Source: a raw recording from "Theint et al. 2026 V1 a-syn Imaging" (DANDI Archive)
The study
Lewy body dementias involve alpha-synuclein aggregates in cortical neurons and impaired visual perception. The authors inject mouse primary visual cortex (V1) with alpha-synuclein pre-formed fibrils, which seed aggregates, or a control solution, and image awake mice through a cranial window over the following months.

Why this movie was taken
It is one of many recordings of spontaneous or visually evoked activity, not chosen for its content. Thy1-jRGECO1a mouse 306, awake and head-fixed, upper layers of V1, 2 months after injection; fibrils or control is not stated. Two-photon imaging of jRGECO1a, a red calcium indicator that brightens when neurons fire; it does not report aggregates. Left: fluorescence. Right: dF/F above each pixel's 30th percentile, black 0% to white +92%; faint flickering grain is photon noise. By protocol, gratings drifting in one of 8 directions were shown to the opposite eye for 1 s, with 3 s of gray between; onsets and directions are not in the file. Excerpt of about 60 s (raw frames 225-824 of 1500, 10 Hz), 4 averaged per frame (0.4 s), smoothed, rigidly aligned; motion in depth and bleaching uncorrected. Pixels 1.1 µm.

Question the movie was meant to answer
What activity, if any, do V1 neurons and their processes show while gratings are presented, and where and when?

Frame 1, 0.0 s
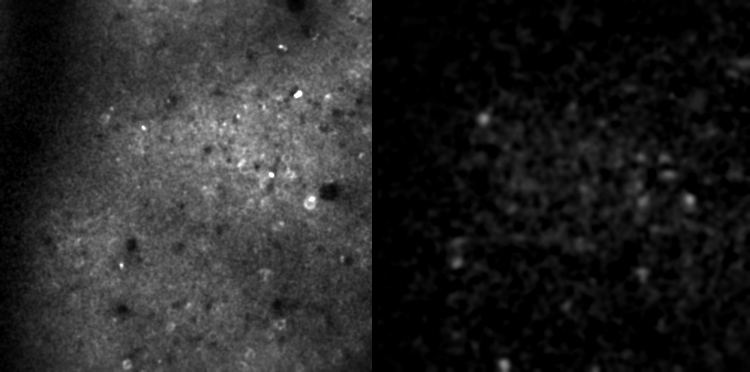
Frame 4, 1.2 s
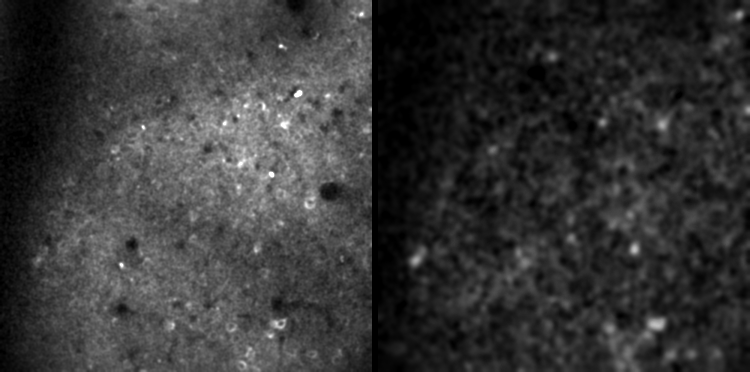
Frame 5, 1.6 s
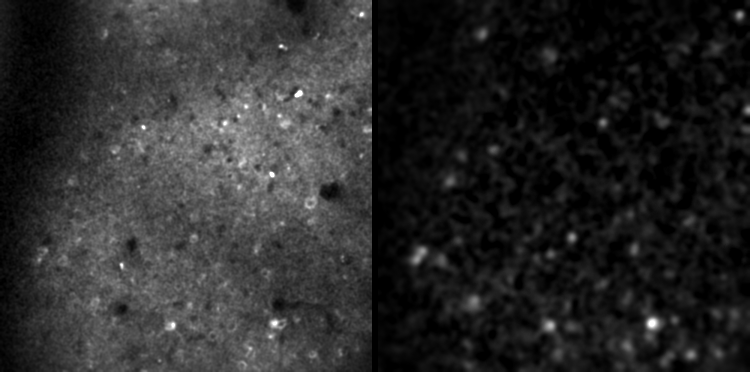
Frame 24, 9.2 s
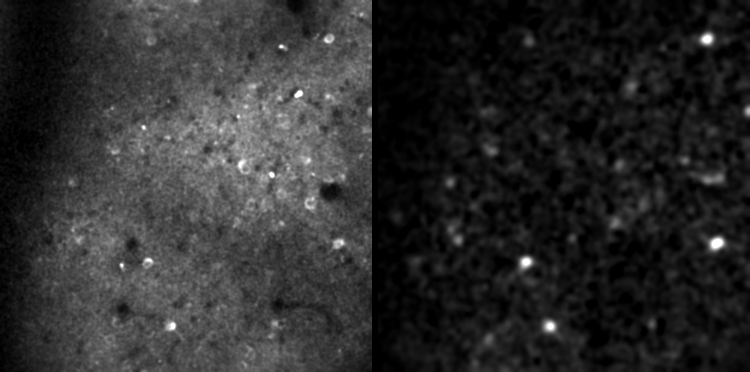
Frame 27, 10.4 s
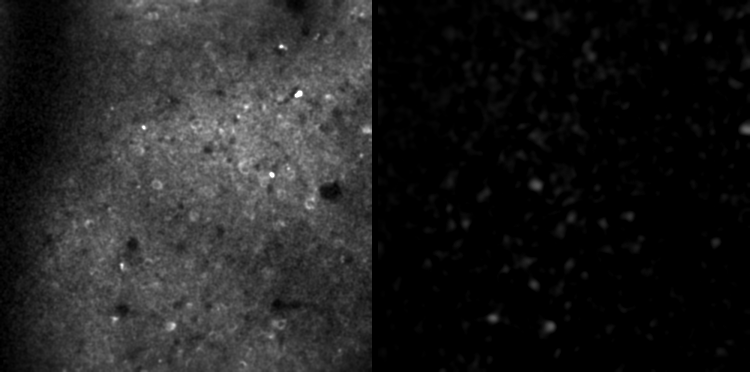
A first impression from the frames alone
A neuron that is active in the gray gaps, goes dark when each bout starts, and often comes back once the bout is over. The soma is raised at 0.0, 12.0, 24.8, 30.4, 32.0, 40.0, 44.0, 47.6, 52.8 and 56.0 s, all between bouts. It is dim or dark at 13.6, 34.0, 42.4, 45.6, 53.2 and 57.6 s, so it runs opposite to the ensembles for every apparent grating direction. At 30.4 s, about 1.2 s after a bout onset, it is already bright, which looks like rebound or release as a 1 s grating ends. A small neighbour about one cell spacing away stays raised from 52.4 through 53.2 s and from 23.6 through 25.2 s while this soma dims. Local movement or a field-wide fall is therefore a poor explanation. Suppression-by-contrast cells are known in mouse V1 but are a minority. Identifying this cell as one is an inference, because stimulus times are missing. A preference for the gray screen or suppression by arousal would look similar.

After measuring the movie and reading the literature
A neuron silenced by every moving grating
One neuron in the mouse visual cortex dimmed in all 15 cycles of one recorded minute at the times when moving stripes appear to have been shown, and brightened in the gray gaps; cells like this are already known.

What could not be tested comes first: grating times, running and pupil are missing, contrast was not varied, and this neuron is not in the other recordings opened. The stimulus clock is therefore inferred from other cells.

That clock is good. Sites across the field share a 4.00 s period and the population pattern returns at 32 s, as eight directions in fixed order would give; the same mouse's black-screen movie shows neither. Distant sites alone give the same period.

On this clock the ring-shaped neuron dims in 15 of 15 cycles, from about 15-22% above baseline to about 3% below, then recovers. The fall is 22% with or without neuropil subtraction. Every slot of the 32 s cycle dips, with no repeatable preference, though only seven pairs could be compared.

Artefacts do not explain it. The cell lies beside a vessel, and vessel shadowing can mimic suppression (PMC7092962). But four steady bright spots are not locked, and only 3 of 26 nearby sites dip as reliably, each by about 7%. The vessel patch, neuropil and a focus measure are weakly locked to 4 s; the focus measure does not predict the soma. Averaging, baseline scaling and alignment cannot create a dip in one soma on this cycle, but they blur its onset to 0.4 s, and only 60 of 150 s were seen.

Under a strict rule the pattern appears in two of four other grating movies: two cells in mouse 271 and one weak cell in a second field of this mouse. Mice 693 and 594 are undecided. No site of 250 passes in the black-screen movie. The rule also admits a few sites that dip during the gray phase, so the timing carries the argument and no fraction of cells is claimed.

Parts of the first reading need narrowing. One of six 'dim' times is mid-recovery. 'Rebound' is not general: post-stimulus gray exceeds pre-stimulus gray in 3 of 15 cycles. The late-gap climb could be slow release or anticipation; mouse 271's cells do not climb.

The best label is a suppressed-by-contrast neuron. The nearest paper opened, PMC7591255, reports such cells as 1-5% of neurons and VIP cells as a major source in V1. What remains new is one more example. Cell type, mechanism and any arousal contribution are untested. Treatment is not stated, so nothing follows about alpha-synuclein, and the source paper could not be read.

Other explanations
1. Arousal, running or eye movement evoked by each grating (about 10%): no behaviour recorded, cannot be excluded.
2. Anticipation of a predictable grating (about 15% as a contributor): late gray exceeds early gray in 10/14 cycles (p=0.013), and in 12/14 (p=0.001) for a second-field cell; but slow release looks the same, the two mouse 271 cells do not ramp (7/14, 5/14), and cells were chosen after the fact.
3. Offset or OFF response (about 10% as main driver): no average overshoot after offset; no repeatable dependence on direction slot (r=-0.16, 7 pairs, weak test).
4. Vessel shadow, movement or focus (about 3%): PMC7092962 describes shadowing. Against: bright spots do not dip, 23 of 26 nearby ROIs lack a 14/15 dip, focus measure unrelated to soma. The vessel patch and focus measure are themselves weakly 4 s-locked.
5. Over-subtraction (about 1%): the raw trace dips by the same 22%.

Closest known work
Nearest, opened in passages: PMC7591255. Same: two-photon calcium imaging of mouse V1, eight drifting directions; says 1-5% of visual neurons are long reported as suppressed by all stimuli, names VIP cells as a major V1 source and plots fractions per Cre line. Differs: GCaMP6f, known cell classes, contrast series. Left as new: only another example, with jRGECO1a in a Thy1 mouse of unstated treatment.
PMC4712148 (passages): cites suppressed-by-contrast cells in mouse LGN (5.4% in Piscopo et al.) and in V1 of behaving mice; found none in its own LGN data.
PMC7092962 (passages): vessel-shadow artefact, tested here.
PMC8643497 (passages): hyperactivity in somatosensory cortex after fibril seeding; different region, nothing on suppressed cells in the passages read.
PMC6098074 (opened): calretinin cells and surround suppression; the passages do not describe this response.
PMC4537103 (abstract opening only): post-stimulus rebound depolarization; a lead only.

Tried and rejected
Matching the soma's surroundings to the other recordings of this mouse: best r about 0.3 at inconsistent offsets. Reading the dark-edge rise as screen light: it grows with local brightness, so scattered or neuropil signal is likelier. Direction dependence: no 8-cycle repeat of dip (r=0.06) or rebound (r=-0.16), from only 7 pairs. Loose counts of suppressed ROIs (20 in main, 11, 14, 4 and 6 in the other grating movies) were dropped: they include small effects, and similar dips occur in non-stimulus windows. No population fraction is claimed. The small spot between soma and vessel is active but not 4 s-locked (p=0.58).
Processing: baseline scaling, one gamma and rigid alignment act on the whole frame or by fixed factors, and cannot make one soma dip on a 4 s cycle. Averaging 4 raw frames gives exactly 10 frames per 4 s, so no aliasing, but blurs onset to 0.4 s. The excerpt is 60 of 150 s, so persistence over the rest is untested.

